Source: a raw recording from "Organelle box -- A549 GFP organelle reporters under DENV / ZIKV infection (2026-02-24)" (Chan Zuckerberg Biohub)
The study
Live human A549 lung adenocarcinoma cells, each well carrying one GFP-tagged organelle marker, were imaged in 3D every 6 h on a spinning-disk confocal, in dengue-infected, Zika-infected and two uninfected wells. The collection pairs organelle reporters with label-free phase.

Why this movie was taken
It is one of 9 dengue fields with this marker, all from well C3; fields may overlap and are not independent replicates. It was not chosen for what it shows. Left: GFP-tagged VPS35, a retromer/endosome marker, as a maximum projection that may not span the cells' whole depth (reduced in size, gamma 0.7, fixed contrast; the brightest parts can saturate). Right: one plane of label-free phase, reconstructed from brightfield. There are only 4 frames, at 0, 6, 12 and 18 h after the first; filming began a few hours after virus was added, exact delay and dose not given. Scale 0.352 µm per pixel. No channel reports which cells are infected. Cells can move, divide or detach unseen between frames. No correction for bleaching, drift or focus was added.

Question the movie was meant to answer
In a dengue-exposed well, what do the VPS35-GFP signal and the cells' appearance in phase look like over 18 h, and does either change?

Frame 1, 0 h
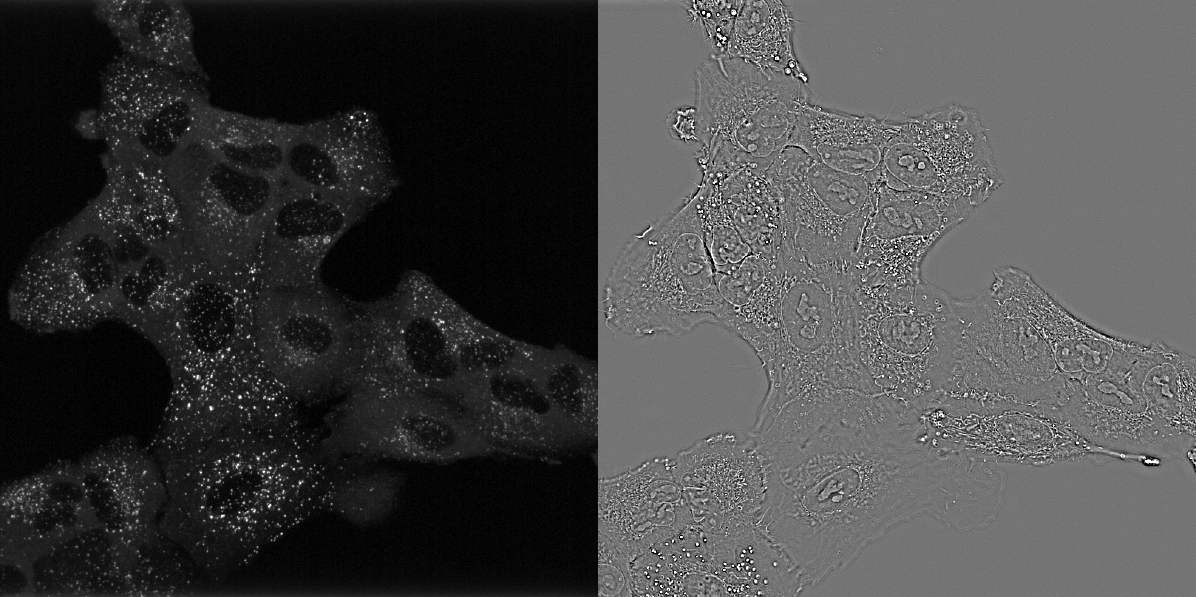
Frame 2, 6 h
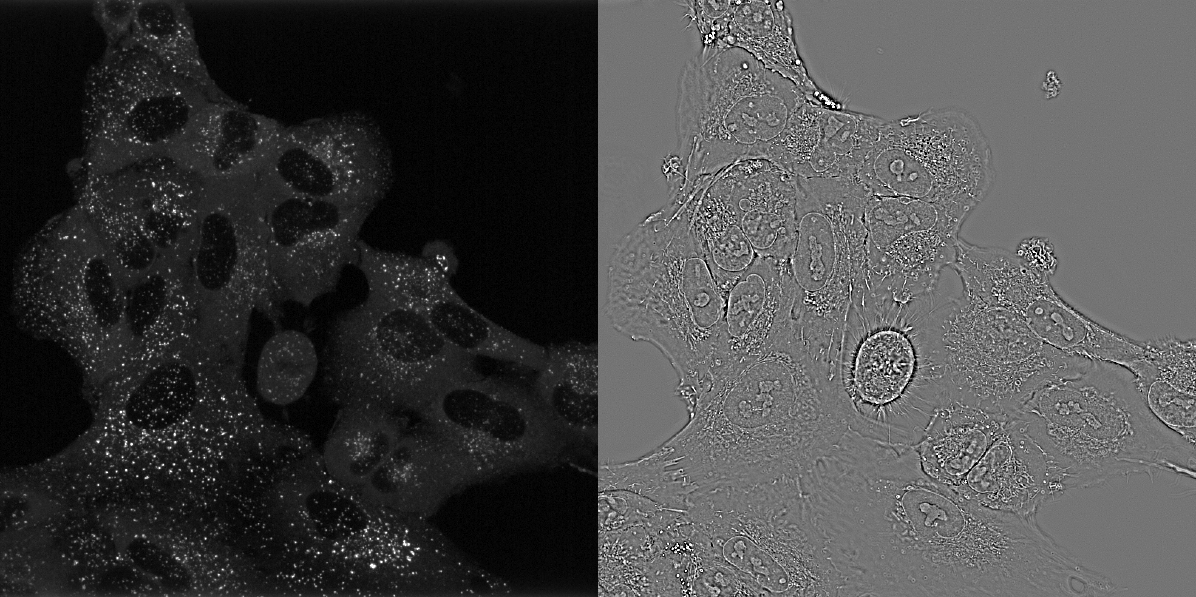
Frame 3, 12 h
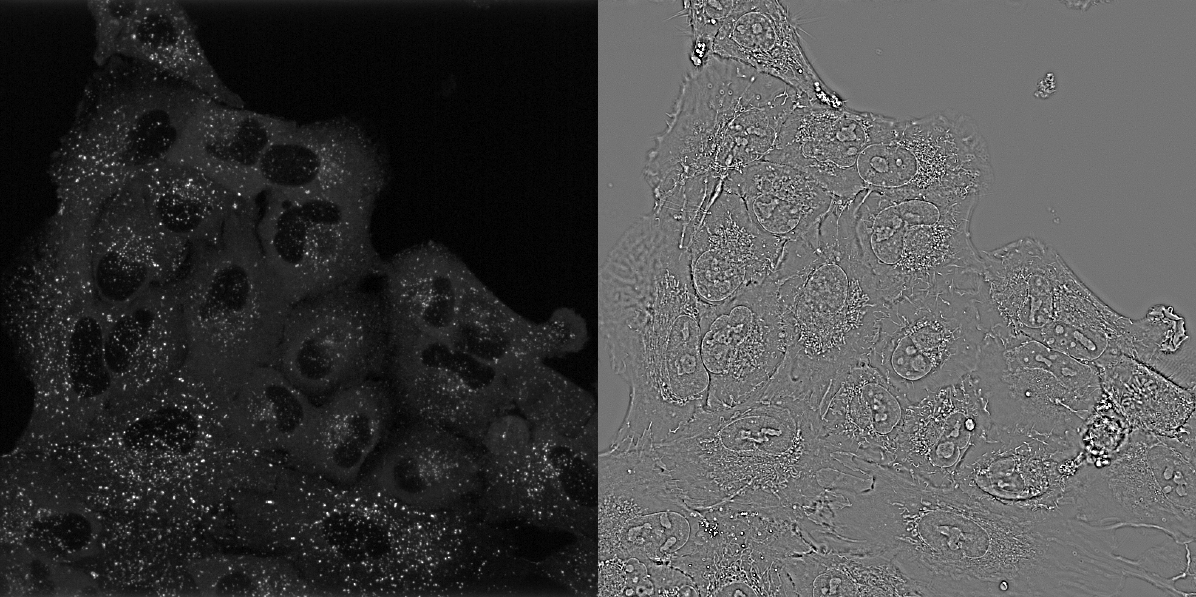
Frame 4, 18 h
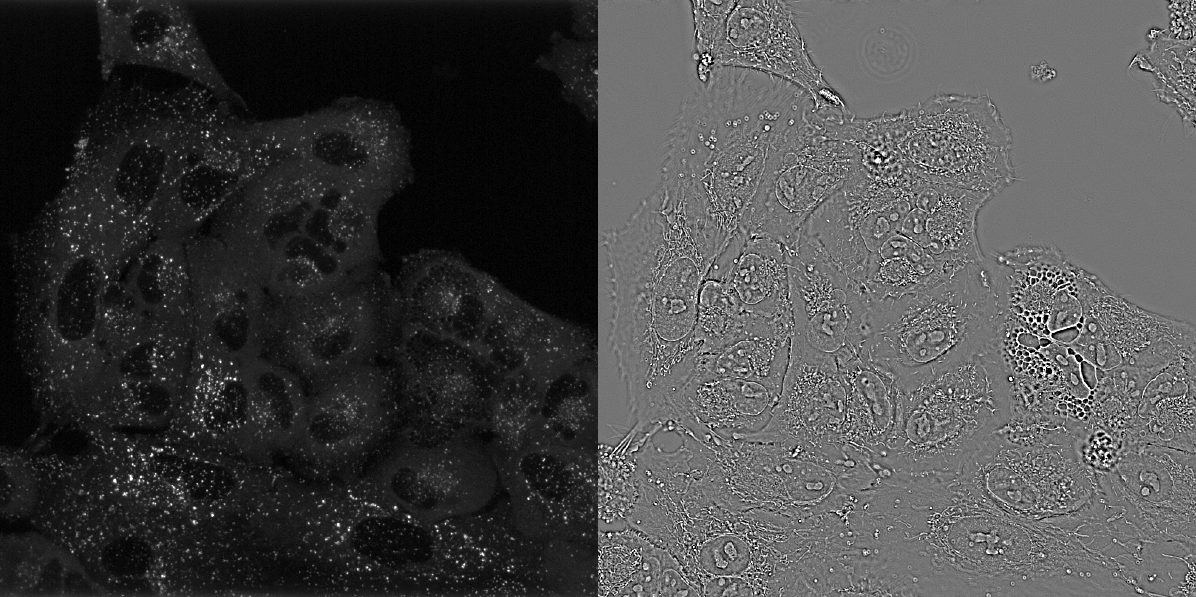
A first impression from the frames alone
A nucleus bends around a VPS35-rich pocket, and three lobed nuclei with satellite bodies later lie there. Seen: a nucleus is oval at 0 h, dented on its lower side at 6 h and deeply bent at 12 h around a round pocket of puncta and granules, with a small VPS35-excluding body nearby. At 18 h three lobed nuclei with small satellites meet at this place, with VPS35 pockets facing outward. Established: endosomes gather around the centrosome, and micronuclei and lobed nuclei follow multipolar or lagging-chromosome mitosis. Inference: extra centrosomes could explain both the pockets and a three-way outcome. A perinuclear viral replication compartment pressing on the nucleus is another possibility, as is crowding by neighbours. No division was caught.

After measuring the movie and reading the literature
Notched nucleus, then three nuclei: possible three-way division
In one lung cancer cell the nucleus bent around a pocket of endosomes, and six hours later three lobed nuclei with fragments lay there, perhaps after an unseen three-way division; bent nuclei of this kind also occur in uninfected wells.

The event is real but single. In GFP and in phase one nucleus near the concave free edge goes from oval (0 h) to notched (6 h) to kidney-shaped (12 h) around a round pocket of VPS35 puncta and granules. Solidity falls 0.90, 0.82, 0.71. At 18 h three lobed nuclei with two satellites form a trefoil there, with nucleolus-like bodies inside and outward pockets, clear for two of three. Single-plane phase shows the same outlines, so the maximum projection did not create them.

The decisive tests cannot be run: no DNA, centrosome, membrane or infection marker exists, and the division itself, if any, fell in a 6 h gap.

The bend looks mostly ordinary. By eye, nuclei curved around VPS35 pockets occur in 5 of 5 other movies, including both uninfected ones. The likeliest cause is the normal juxtanuclear organelle pocket, presumably around the centrosome. Against a purely host cause, automated low-solidity masks at 18 h were 17 of 46 in uninfected, 29 of 60 in DENV and 16 of 24 in ZIKV fields. These masks are unreliable and fields are not independent, so I draw no effect from them, but I put host behaviour at 70% only. Zika is known to bend nuclei around a toroidal compartment, and DENV-2 to form similar compartments more slowly (PMC8699624).

The trefoil is best read as the result of an abnormal, probably tripolar, mitosis, at about 50%. Radial placement, satellites and outward pockets favour it. Area is contradictory: hand-traced phase outlines rise 284 to 447 µm2, but GFP masks only 240 to 251 µm2, which would suit fragmentation. One neighbour cannot be followed uniquely, so a two-way division plus an incoming nucleus remains possible. Whether the nuclei share one cell is unknown: no GFP seam is resolved, yet a short dark phase line lies between them.

The first reader's unifying idea, extra centrosomes causing both bend and three-way outcome, is not supported: only one pocket is seen before the change, and I found 0 clear trefoils in five other movies.

The nearest known paper opened, PMC5303270, reports supernumerary centriolar foci and multipolar spindles in DENV-2-infected HeLa; whether that applies here is untested. The record has no paper and does not mention this. What is left as new is one VPS35-labelled A549 example. Histone, centrosome and membrane labels at minute intervals, with a virus stain, would settle it.

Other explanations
For step b (with tripolar mitosis 50%):
1) Bipolar division with missegregation plus an incoming neighbour or a split daughter nucleus: about 25%. For: one neighbour not uniquely tracked. Against: symmetrical trefoil.
2) Interphase fragmentation of one nucleus: about 15%. For: GFP area 240 to 251 µm2. Against: separate pockets, phase area up.
3) Unrelated neighbours, the bent nucleus having left intact: about 10%. For: borders unresolved. Against: no bent nucleus found leaving nearby; satellites appear with the three nuclei.
For step a:
4) Viral replication compartment as main cause of the bend: about 20%; remaining 10% crowding or movement. For: ZIKV bends nuclei and DENV-2 makes similar toroidal compartments; mask counts lean that way. Against: pocket at 0 h, notches in uninfected movies, no infection marker.
Separate, conditional on a multipolar mitosis:
5) DENV-induced centriole amplification: about 15%; published in HeLa, untested here.
6) Imaging artefact: under 3% for the shapes, since two channels agree.

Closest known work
Nearest: PMC5303270 (opened). DENV-2 and ZIKV give supernumerary centriolar foci and multipolar spindles in HeLa. Same: flavivirus, human cancer line, multipolar mitosis. Differs: fixed, infection and centriole stained; no notch or endosome pocket was seen in the passages read.
PMC8699624 (opened): ZIKV viroplasm is toroidal around the centrosome and bends the nucleus into a bean; DENV-2 forms similar ones more slowly; mitoses seen looked bipolar and centrosome number was unchanged in SNB-19. Differs: ER/viral markers, no three-nucleus outcome.
PMC13517270 (opened): ZIKV NS3 builds a similar compartment.
PMC4350100 (opened): lobulated nuclei from misplaced microtubules at telophase after YB-1 loss, without multipolar spindles.
PMC4891019 (opened): chrysotile, cytokinesis regression, multinucleation and multipolar mitosis, including the LC-HK2 lung line.
PMC5575028 (opened): tripolar mitosis in human embryos.
PMC13325660 and PMC6721694 (abstracts only): spontaneous and heat-induced multipolar mitosis in cancer cells.
Left as new: only this single VPS35-labelled A549 sequence, with its 6 h gaps.

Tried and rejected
- Low-solidity counts as an infection test (first run, a check, printed nothing). At 18 h: DENV 7/12, 10/22, 12/26; ZIKV 16/24; uninfected 7/19, 10/27. At 0 h: DENV 7/17, 4/20, 8/13; ZIKV 9/12; uninfected 11/19, 6/18. Not used for or against infection: masks are spoiled by puncta and touching nuclei, and the count has no validation against hand-scored nuclei.
- Area as a test of mitosis versus fragmentation: 1.05 times (GFP) against 1.57 times (phase): contradictory.
- GFP seam profile for cell number: inconclusive; not tested on a known border between closely apposed daughters.
- Neighbour tracking 12-18 h: not unique.
- Extra centrosomes behind the early bend: not supported, single pocket.

